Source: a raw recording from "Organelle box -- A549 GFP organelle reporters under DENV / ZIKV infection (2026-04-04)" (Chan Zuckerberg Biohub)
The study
Live A549 human lung adenocarcinoma cells, each well carrying one GFP-tagged organelle marker, were imaged in 3D every 6 h on a spinning-disk confocal, either uninfected or infected with Dengue or Zika virus. For this marker each condition is a single well; fields of one well may overlap and are not independent replicates.

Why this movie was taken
It is one field of the Zika-infected well (A3), from a collection made to follow organelles over time with and without infection. It was not chosen for what it shows and may be uneventful. Left: GFP-tagged LAMP1, a lysosome marker, as a maximum projection that may not span the cells' whole depth, shown in grey with gamma 0.7 and fixed contrast; the brightest parts can saturate. Right: label-free phase of the same field, one plane. Scale 0.352 µm per pixel. Only 5 frames, at 0, 6, 12, 18 and 24 h after the first; filming began a few hours after virus was added, dose not given. No channel reports which cells are infected. Cells can move, divide or detach unseen between frames. Bleaching, drift and focus are uncorrected.

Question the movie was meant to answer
Do the LAMP1 signal (amount, brightness, distribution) and the cells' shape and number change over 24 h in a Zika-infected well, and does any change differ from uninfected or Dengue-infected wells?

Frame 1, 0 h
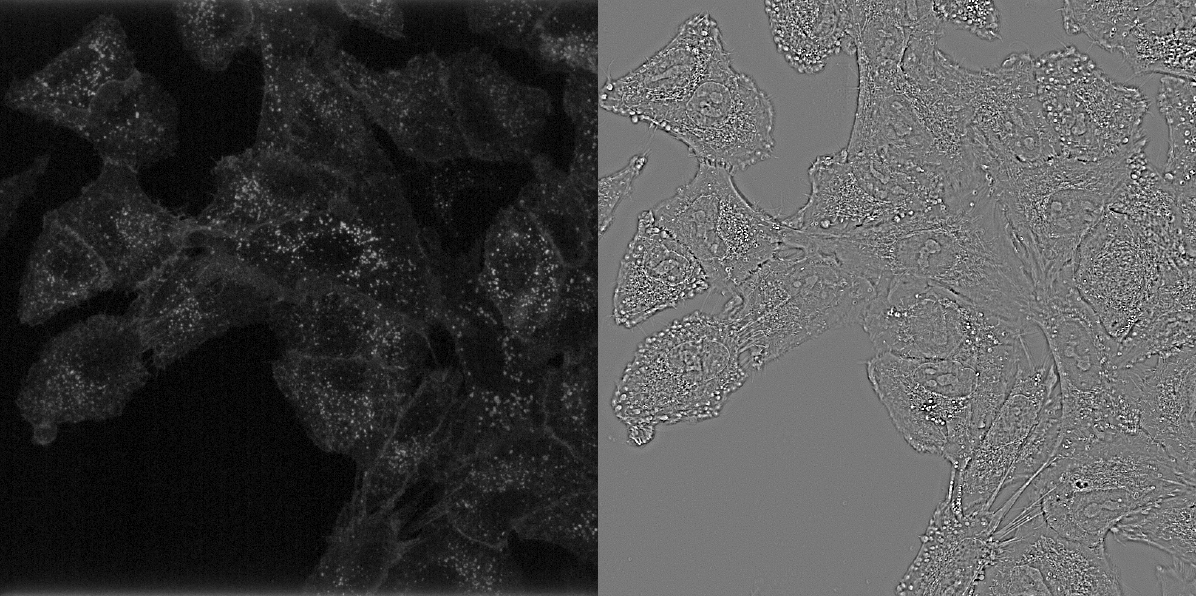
These A549 cells, an epithelial-like line from a lung adenocarcinoma, digest what they take up and recycle worn components in acidic lysosomes. LAMP1, a heavily glycosylated protein of the lysosomal membrane, also marks late endosomes. Newly made LAMP1 travels through the Golgi, partly by way of the plasma membrane, and motors carry LAMP1 compartments along microtubules between the cell centre and the periphery. In other work, Zika virus enters by endocytosis, fuses from acidifying endosomes and replicates on remodelled ER, so infection meets this pathway at entry and may later alter it through autophagy, stress or death. The experiment asks whether that happens over the next 24 h.

A few hours after virus addition, the cells look attached and viable: most are flat and spread, with visible nuclei, in a patchy sheet beside open substrate. LAMP1 sits in many separate puncta, clustered beside the nucleus in some cells and dispersed in others, and differs in brightness between neighbours. Fainter LAMP1 outlines cell borders and fine protrusions, probably a surface pool raised by tagged-protein expression. Phase-bright granules crowd some cell margins, and one cell bears a small bleb at its edge; neither identifies infection. This is an early reference state, not a pre-infection baseline.

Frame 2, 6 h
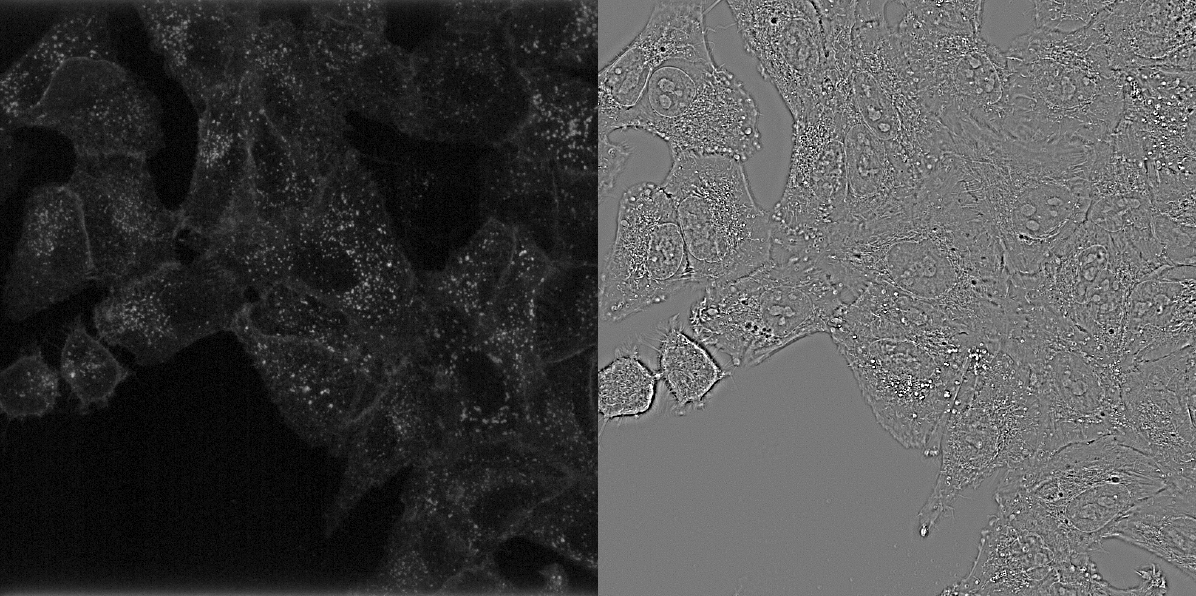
The cells stay attached and keep migrating and spreading, with no widespread rounding or loss, so this field shows no general cytopathic effect yet. Cells along the upper gap have narrowed it by extending into open substrate, while one cell at the lower free edge tapers into a thin tail, as a migrating cell does when its rear releases slowly. Phase-bright granules crowd fewer margins than before, which probably reflects flatter, better-spread edges.

Where the broad, blebbed cell lay, two small, compact cells now sit side by side. They are probably its daughters respreading after mitosis, but the division went unseen; two arriving or partly retracted cells could look the same.

LAMP1 remains in separate puncta, with juxtanuclear clusters persisting in several cells and surface signal still tracing borders, so lysosomal organization is broadly preserved. Beside the compact cells, a neighbour now holds several dark, round inclusions in phase, perhaps vacuoles or lipid droplets. Separately, two adjoining cells at the far shoulder of the lower gap already carried clusters of refractile granules at 0 h and now carry roughly twice as much in the imaged plane, through accumulation or a focus change. Neither kind of inclusion, nor the unchanged LAMP1 pattern, reveals who is infected.

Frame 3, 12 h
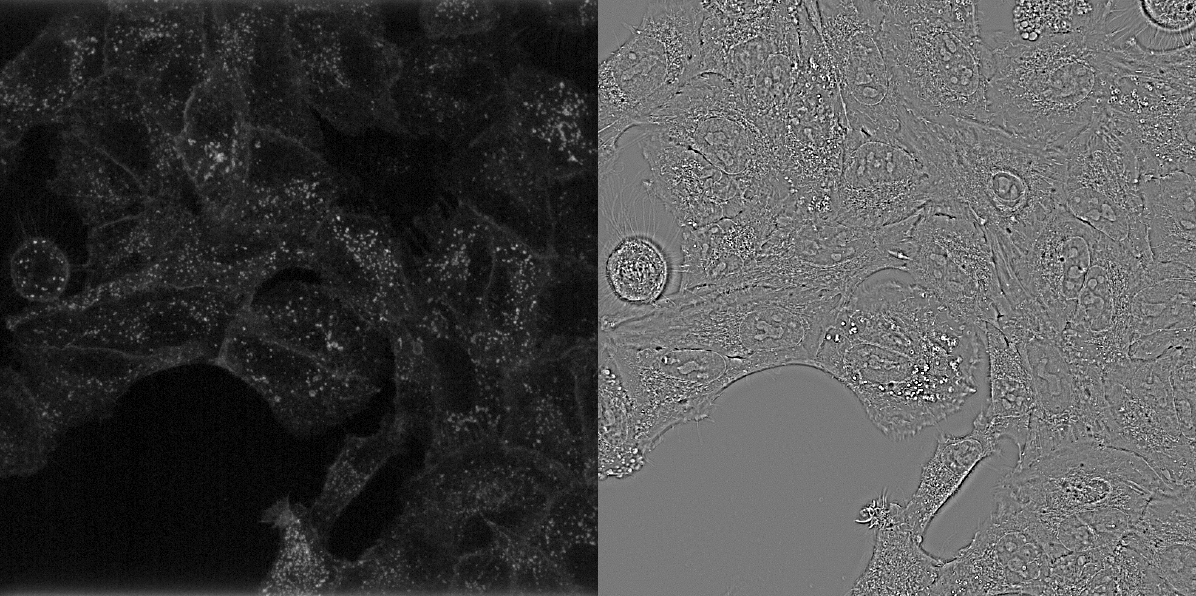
The cells are closing the sheet's open spaces by migrating and spreading. They have largely filled the upper gap, and flat cells now occupy the lower-left area where the two compact cells sat, so those probably respread, though six hours is too long to track them. Along the remaining gap, elongated cells share a smooth, concave edge, a shape that suggests actomyosin tension carried between anchored neighbours.

One cell at the left has rounded up to about 20 µm, leaving fine retraction fibres attached to the substrate. Its smooth outline, with LAMP1 puncta around a darker centre, favours mitosis over death; another rounded cell lies at the upper edge. A nearby cell crowded with phase-bright globules still holds LAMP1 puncta. It resembles globule-margined cells present at 0 h, and such cells also occur in uninfected fields, so its look is not a sign of death or infection.

The two adjoining cells beside the lower gap keep their refractile inclusions. The dark inclusions seen at 6 h in the cell next to the compact pair are no longer evident among the flat cells there; they may have cleared or left the focal plane, or their cell may have moved.

Lysosomes remain separate puncta in most cells, but one cell holds a coarse, bright juxtanuclear LAMP1 cluster, perhaps enlarged or clumped late endosomes and lysosomes. This is cell-to-cell variation, not a field-wide shift.

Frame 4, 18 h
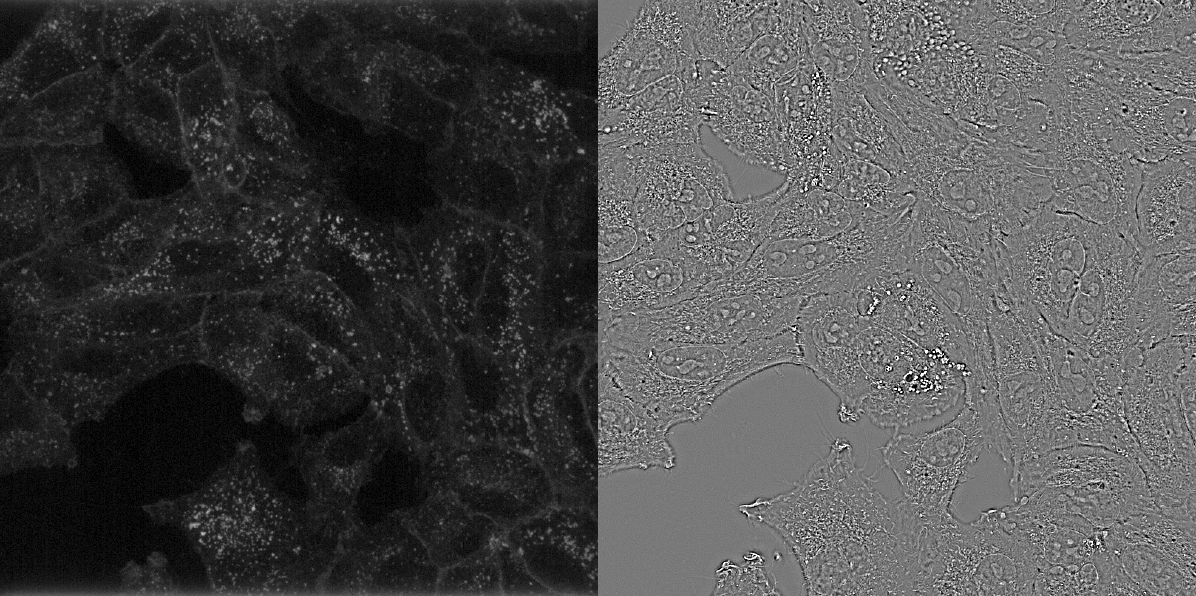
The cells keep moving into open substrate, and the sheet rearranges as it fills: bare substrate falls from about 15% to 9% of the field. A cell with abundant LAMP1 puncta, probably the one that entered from below as a narrow, fringed tip, now spreads broadly across the lower gap with pointed protrusions. Its puncta span a wide cell body, probably because microtubule-based transport redistributes lysosomes as the cell flattens. The slender cell beside it has become shorter and broader. Closure is not uniform: a small hole lies between upper-left cells where cells sat at 12 h. It may have opened by retraction or contact loss, or be a remnant of the left-hand gap displaced as cells moved around it.

The rounded left-hand cell is gone and flat cells occupy its place, which fits mitotic exit and respreading, although detachment and replacement remain possible. The two adjoining cells with refractile inclusions beside the lower gap stay attached and retain them, so the inclusions have not been rapidly lethal.

Some flat cells remain nearly LAMP1-dark, suggesting low tag expression. The coarse LAMP1 puncta in the cell near the upper-left hole have spread out somewhat but persist. Elsewhere, puncta and juxtanuclear clusters persist. The field shows neither general cell loss nor a shared lysosomal shift, but infected cells remain unidentified.

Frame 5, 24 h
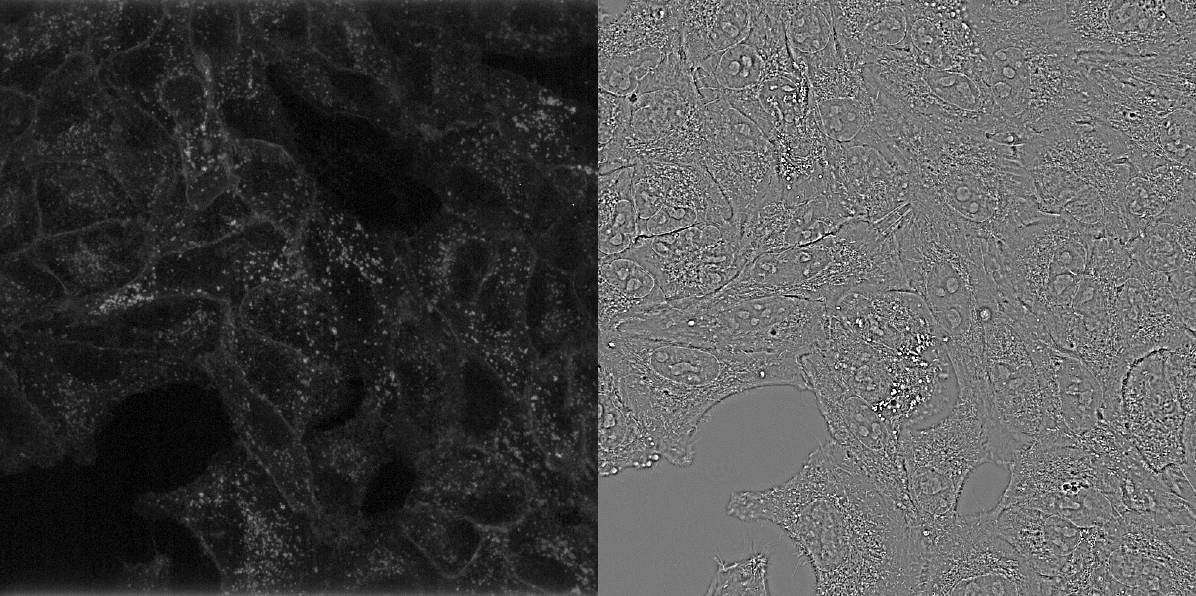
The cells are sealing the sheet by migrating and stretching across its gaps, though more slowly: bare substrate falls only from about 9% to 7% of the field. The upper-left hole is closed, so that break in contact was temporary. An elongated cell now bridges the lower gap, joining the concave edge to the broad cell below, and the smaller hole beside it has shrunk to a smooth oval. Crawling lamellipodia and contractile edge tension probably both contribute.

The two adjoining cells with refractile inclusions remain attached and hold about as many as at 18 h. The inclusions show no clear LAMP1 rims, which only weakly favours lipid droplets or non-lysosomal vacuoles, because the phase image is a single plane and LAMP1 a projection. In other work Zika virus can cause ER-derived vacuolation [PMC6971992], but granule-rich cells also appear in uninfected fields, and nothing here shows that these cells are infected.

One left-hand cell has gathered its lysosomes into a tighter cluster, while the broad lower cell's brightest puncta are slightly dimmer, perhaps from flattening, bleaching or focus. Most cells keep separate puncta. Over 24 h this field shows neither general cytopathic effect nor a shared lysosomal shift. Intact cells do not argue against infection: in other work, wild-type A549 monolayers kept their confluency for six days after low-dose Zika [PMC7349056].

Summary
A549 cells digest cargo in lysosomes, which carry LAMP1 and are moved between the nucleus and cell edge by microtubule motors. A weaker LAMP1 pool outlines the plasma membrane. Zika enters through the endocytic part of this pathway.

At 0 h, flat cells formed a patchy sheet with separate LAMP1 puncta, some clustered beside nuclei. By 6 h the cells had spread into open substrate, and two compact cells occupied a former broad cell's place, perhaps after division. By 12 h the upper gap was largely filled, a concave free edge bordered the lower gap, and a rounded, probably mitotic cell had appeared; flat cells occupied its place at 18 h. A hole seen among upper-left cells at 18 h, newly opened or displaced, had closed by 24 h, when an elongated cell bridged the lower gap. Throughout, the sheet kept its attachment, and lysosomes stayed mostly punctate. Migration, spreading and probably some proliferation dominated, without general cytopathic effect.

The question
Partly. Bare substrate fell from about 25% to 7% of the field over 24 h, from spreading and migration and possibly division; cells were not counted, and they cross the field edge. LAMP1 was steady: mean signal over cells and the share of cell area in puncta (about 10–11%) each varied by only around 10% or less. A coarse cluster, most compact at 12 h and still coarse at 24 h, and a tighter one at 24 h are differences between individual cells.

Two other Zika fields and one Dengue field also filled their gaps, with puncta share steady or slightly up (by about 8–20%). In two uninfected fields, which also filled most or all of their gaps, it fell by about 12% and 44%. That hints at better-kept LAMP1 puncta in the infected wells, but the uninfected fields already had fewer at 0 h and differ greatly from each other. With one well per condition, unmarked infected cells, no pre-infection frame, and bleaching and focus uncorrected, this cannot be assigned to virus, and nothing separates Zika from Dengue. Lack of cell loss is not evidence against infection: wild-type A549 monolayers kept their confluency for six days after low-dose Zika [PMC7349056].

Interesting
1. Two adjoining cells bordering the lower gap carry refractile inclusions at every time. Their area in the imaged plane roughly doubled by 6 h, rose more slowly to 18 h, then levelled off, while the cells stayed attached. The dark inclusions seen at 6 h in a cell near the compact pair are separate and were not evident later. Lipid droplets, vacuoles or engulfed material are possible, and granule-rich cells also occur in uninfected fields. The persistence is clear; the increase could partly be focus, and the cause is unknown. Test with lipid dye, an endocytic tracer and viral-antigen staining.

2. A nearly LAMP1-dark area in the upper right, occupied by flat cells in phase, persists across the movie, with a few faint puncta in the earlier frames. Low tag expression is likely, but low lysosome content is possible, and individual identities are uncertain. Test with antibody against endogenous LAMP1 and an acidic-organelle dye.

3. The lower gap keeps a smooth concave edge from 12 to 24 h while other cells crawl across the opening. A shared actomyosin cable could hold it, as at concave epithelial edges in other work [PMC12527913]; confidence is moderate for the shape, low for the mechanism. Test by imaging actin and myosin every few minutes, then cutting the edge with a laser or inhibiting myosin.

